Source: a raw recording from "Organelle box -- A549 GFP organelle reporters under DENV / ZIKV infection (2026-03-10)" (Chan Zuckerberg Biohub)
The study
Live A549 human lung adenocarcinoma cells, each well carrying one GFP-tagged organelle marker, were imaged in 3D every 6 h on a spinning-disk confocal in two uninfected wells, a Dengue-virus well and a Zika-virus well. The collection allows a marker to be compared across these conditions.

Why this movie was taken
It is one of 16 Dengue fields with this marker (well C5); 29 uninfected and 16 Zika fields share its layout and fixed contrast. It was not chosen for what it shows. Left: GFP-tagged G3BP1, a marker for stress granules, as a maximum projection that may not span the whole cell depth, shown at gamma 0.7; the brightest parts can saturate. Right: label-free phase reconstructed from brightfield, one plane. Scale 0.353 µm per pixel. Four frames, at 0, 6, 12 and 18 h after the first; filming began a few hours after virus was added, exact delay and dose not given. No channel reports which cells are infected. Cells can move, divide or detach unseen between frames. Bleaching, drift and focus are uncorrected. Fields of one well may overlap and are not independent replicates.

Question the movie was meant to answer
Do the distribution and brightness of GFP-G3BP1, and the number and shape of the cells, change over 18 h in a Dengue-infected well, and if so, in which cells and when?

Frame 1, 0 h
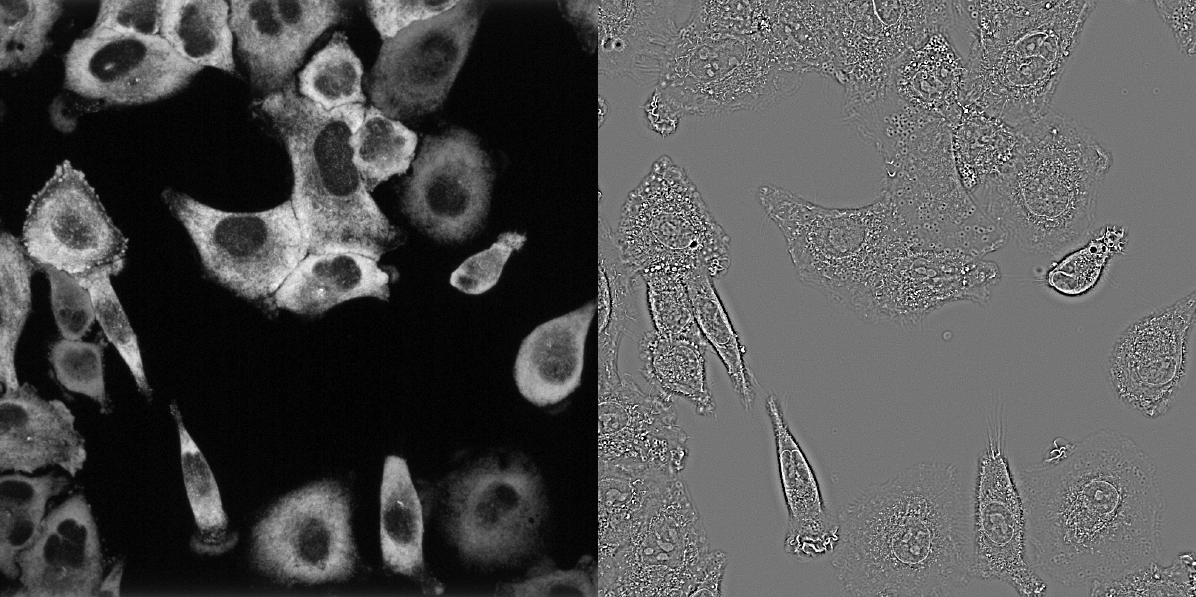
These A549 lung epithelial cells carry GFP-G3BP1, an RNA-binding protein that normally stays dispersed in the cytoplasm. When stress halts translation initiation, mRNAs released from ribosomes bind G3BP1, which condenses with them into stress granules. Dengue is a positive-strand RNA virus that replicates on ER membranes. Its double-stranded RNA can trigger that response through the kinase PKR, yet in other studies dengue-infected cells formed few or no granules and resisted their induction (PMC5225315), and dengue's short non-coding RNA binds G3BP1 (PMC4081823). The movie therefore asks whether G3BP1 condenses, changes in amount or stays dispersed, and whether the cells survive.

At this first time point, a few hours after virus addition, the cells are not mounting an obvious granule response: G3BP1 fills the cytoplasm and is largely excluded from the nuclei. Several cells have one or a few small bright spots, often close to the nucleus, clearest beside a lobed nucleus in the central cluster. Uninfected cells of this line carry similar spots, so they are probably baseline, perhaps GFP gathered near the centrosome, rather than an early response to virus. G3BP1 level differs widely between neighbours, probably from uneven expression and cell thickness, so brightness alone cannot identify infected cells.

The layer is subconfluent, with broad, flat cells, spindle-shaped cells that are probably migrating, and one small, compact, phase-dense cell with a vesiculated end that may be poorly attached or stressed. One left-hand cell has a beaded margin, as some uninfected cells also do. Without an infection marker, none of this can be assigned to dengue.

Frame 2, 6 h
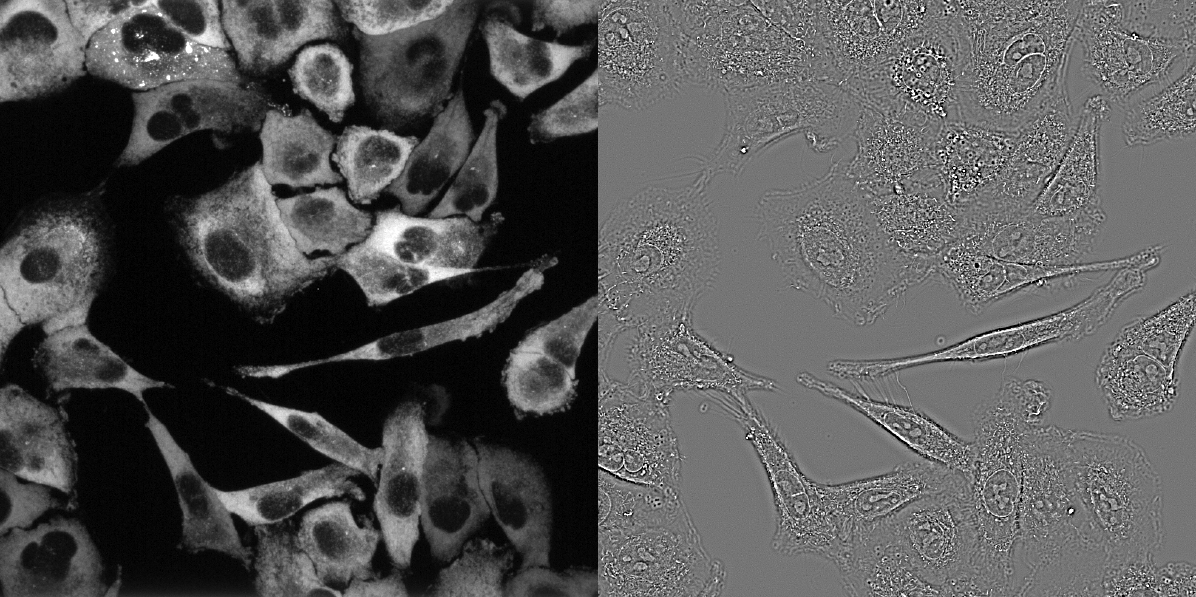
One cell at the upper edge of the layer now shows a candidate stress-granule response: many bright G3BP1 foci of varied size are scattered through its cytoplasm, while its neighbours keep G3BP1 dispersed. Condensation on stalled mRNAs would produce this pattern. PKR sensing of dengue RNA could be the trigger, but so could unrelated stress or aggregation of overexpressed GFP-G3BP1; still, three uninfected fields contain no cell like it at this time. The cell remains spread and attached, so the foci do not accompany visible death.

The spotted cell of the central cluster has not gone the same way. Two bright neighbours with lobed nuclei now sit near its position, possibly its daughters, and only one holds a faint cluster beside its nucleus, which fits a baseline spot better than a growing granule response.

Elsewhere the cells look motile and viable. Several have stretched into long spindles across the gaps. At the right edge, where one cell with a single nucleus sat, two nuclei now lie on either side of a sharp cell boundary, so that cell has probably divided. Cells cover about 55% of the field, up from 44%, through spreading, division, immigration or a mixture. The compact cell is no longer where it was; it may have respread, moved or detached.

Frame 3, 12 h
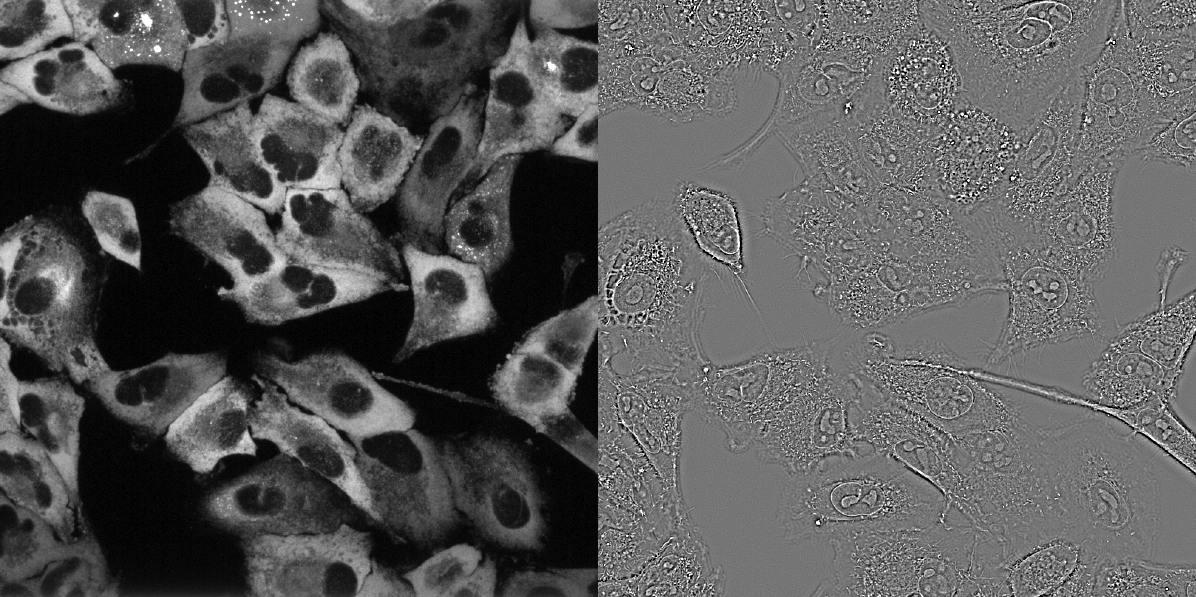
G3BP1 foci now appear in more than one part of the layer, although most cells still keep the protein dispersed. At the upper edge, a cell that is probably the earlier responder holds large clumps and scattered spots. If it is the same cell, its condensates have persisted or re-formed, and small granules may have fused. A nearby cell, partly outside the field, is filled with small round foci, and another beside the central cluster has many around its nucleus. A lower cell shows only faint puncta. The uninfected fields show no such cells at this time, so the foci go with the infected well. In other work on dengue-infected A549 cells, PKR-dependent phosphorylation of eIF2α, the step that stalls initiation, began only after 12 h of infection (PMC10653888), so asynchronous infection and late PKR activation would fit. GFP aggregation or unrelated stress in single cells remains possible.

A second kind of redistribution is starting: one upper-right cell gathers G3BP1 into a single bright clump beside its nucleus, larger than the small juxtanuclear spots of uninfected cells.

A broad cell at the left has developed rounded, G3BP1-excluding vacuoles, also visible in phase, and a brighter G3BP1 band beside its nucleus. The vacuoles could be swollen ER, endosomes or macropinosomes; such swelling is not specific to dengue.

Migration and respreading have replaced most central spindles with broader cells. One small, phase-dense cell trails a thin process, but widespread rounding or loss is absent.

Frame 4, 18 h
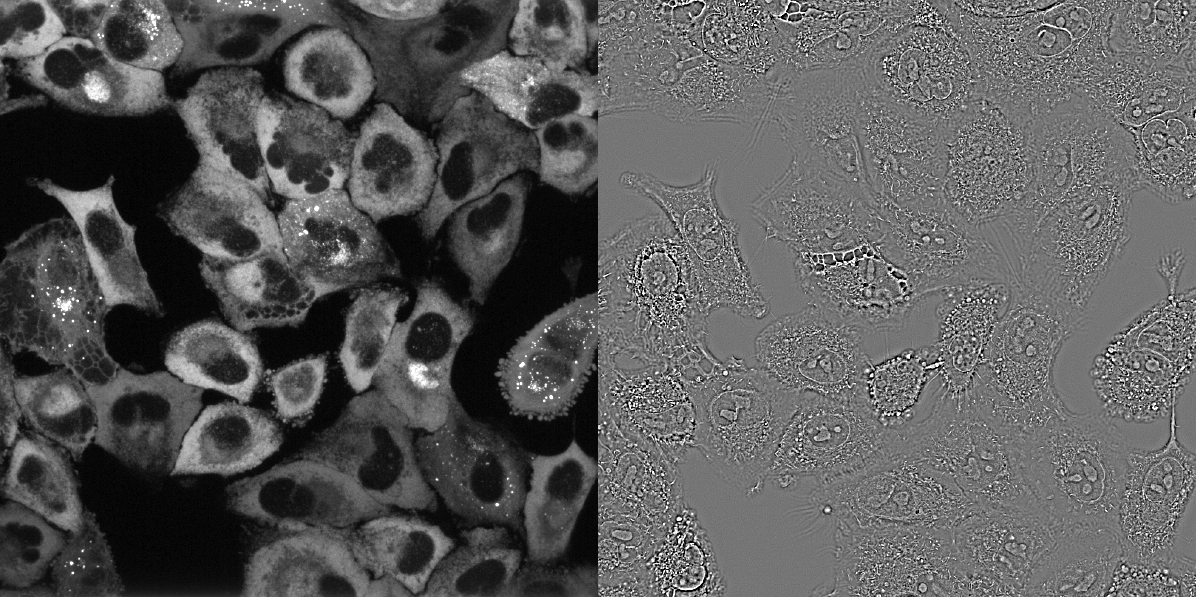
G3BP1 condensation has spread from about three clear cells to about seven, though most still keep the protein dispersed. A central-cluster cell that was nearly smooth at 12 h now holds scattered foci and a cluster beside its nucleus; the vacuolated left cell, both members of the right-edge pair, a lower-right cell and a dim lower-left cell also carry foci. In the right-edge pair the dispersed G3BP1 has become dimmer and more even, as expected if the foci draw on it, and the sharp boundary between the two cells is no longer visible; they may have merged or may overlap. A cell near the position of the spotted cell beside the cluster has lost its foci and shows only a soft haze beside the nucleus. If it is the same one, its condensates dissolved, as stress granules can and stable aggregates usually do not.

A second pattern, first seen in one cell at 12 h, is now clear in several: G3BP1 gathers in one compact mass beside the nucleus, very bright and grainy in two cells, softer in others. This could mark recruitment to dengue's perinuclear ER compartment, or an aggresome; related flaviviruses gather their replication vesicles into a juxtanuclear aggresome in A549 cells (PMC13288479). An ER or RNA marker would separate these.

Another central cell has gained G3BP1-excluding vacuoles, others appear at the upper edge, and those of the left cell have grown into a honeycomb. The right-edge pair, beaded since 6 h, now has larger blebs, and a small central cell is beaded too; such margins also occur without virus. Foci, juxtanuclear masses and vacuoles of this kind are absent from three uninfected fields, so the late, uneven stress goes with the infected well, still without widespread cell loss.

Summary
G3BP1 normally stays dispersed in the cytoplasm. When translation initiation stalls, it condenses with the released mRNAs into stress granules. Dengue RNA can trigger this through PKR, although flaviviruses often suppress it. At 0 h the A549 cells kept G3BP1 dispersed, apart from small spots, often beside the nucleus, that uninfected cells also show. By 6 h a cell at the upper edge carried many foci of mixed size. By 12 h about three separate cells held many foci, one gathered G3BP1 into a clump beside its nucleus, and one broad cell at the left had G3BP1-excluding vacuoles. By 18 h about seven cells held foci, including that vacuolated cell and the right-edge pair, several had a compact juxtanuclear mass, and vacuoles had appeared in more cells. The layer meanwhile became more crowded, and many spindle-shaped cells gave way to broader ones. Most cells stayed attached with dispersed G3BP1, so the response was late, patchy and compatible with short-term survival. Asynchronous infection would fit, and so would the late, PKR-dependent eIF2α phosphorylation reported in dengue-infected A549 cells (PMC10653888), but no marker shows which cells are infected.

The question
The movie answers this partly. G3BP1 distribution clearly changes in a minority of cells: one at 6 h, about three at 12 h and about seven at 18 h, in several parts of the layer. Three uninfected fields from two wells show no comparable cells at any time, whereas a second Dengue field and a Zika field show them at 12 and 18 h. The change therefore goes with infection at the level of the well, but it is not specific to dengue and cannot be assigned to infected cells. Mean brightness within the cell area falls by about 18%, against 7 to 11% in the uninfected fields; bleaching, cell spreading and saturation could account for much of this, so a loss of G3BP1 is not shown. Cell number rises from roughly 30 to just over 40, and the covered area from 44% to 72%, through division, spreading and perhaps immigration, without widespread rounding or loss; uninfected fields fill in similarly. Vacuoles appear at 12 h and spread by 18 h. Beaded margins are weak evidence of stress, because one cell had them at 0 h, the right-edge pair from 6 h, and uninfected cells have them too.

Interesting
1. Some cells hold G3BP1 in one compact juxtanuclear mass rather than scattered granules, first in one cell at 12 h and in several at 18 h. The second Dengue field has such cells at 18 h; the uninfected fields have none as large. This could be viral-compartment recruitment or an aggresome, as West Nile and Zika viruses form in A549 cells (PMC13288479). In the softer cases it could be cytoplasm thickened beside an indented nucleus. The pattern is clear, its nature uncertain. Stain for double-stranded RNA, dengue NS3, vimentin and p62.

2. The broad left-hand cell had vacuoles at 12 h and foci at 18 h, a vacuolated central cell has a juxtanuclear mass, and a vacuolated cell in the second Dengue field also has foci. Membrane swelling may precede G3BP1 reorganisation, but the order is seen in only one cell and the earliest responder showed foci without obvious vacuoles; confidence is low. Image ER and endosome markers with G3BP1 every few minutes, in infected and uninfected cells.

3. Foci may be reversible: a cell beside the central cluster is spotted at 12 h, and a likely match at 18 h has only a juxtanuclear haze. That would favour stress granules over stable aggregates, and sporadic, oscillating granules have been reported in dengue-infected liver cells (PMC5225315), but its identity is uncertain across 6 h. Track cells at short intervals, test dissolution with cycloheximide, and check for poly(A) RNA and eIF3 in the foci.

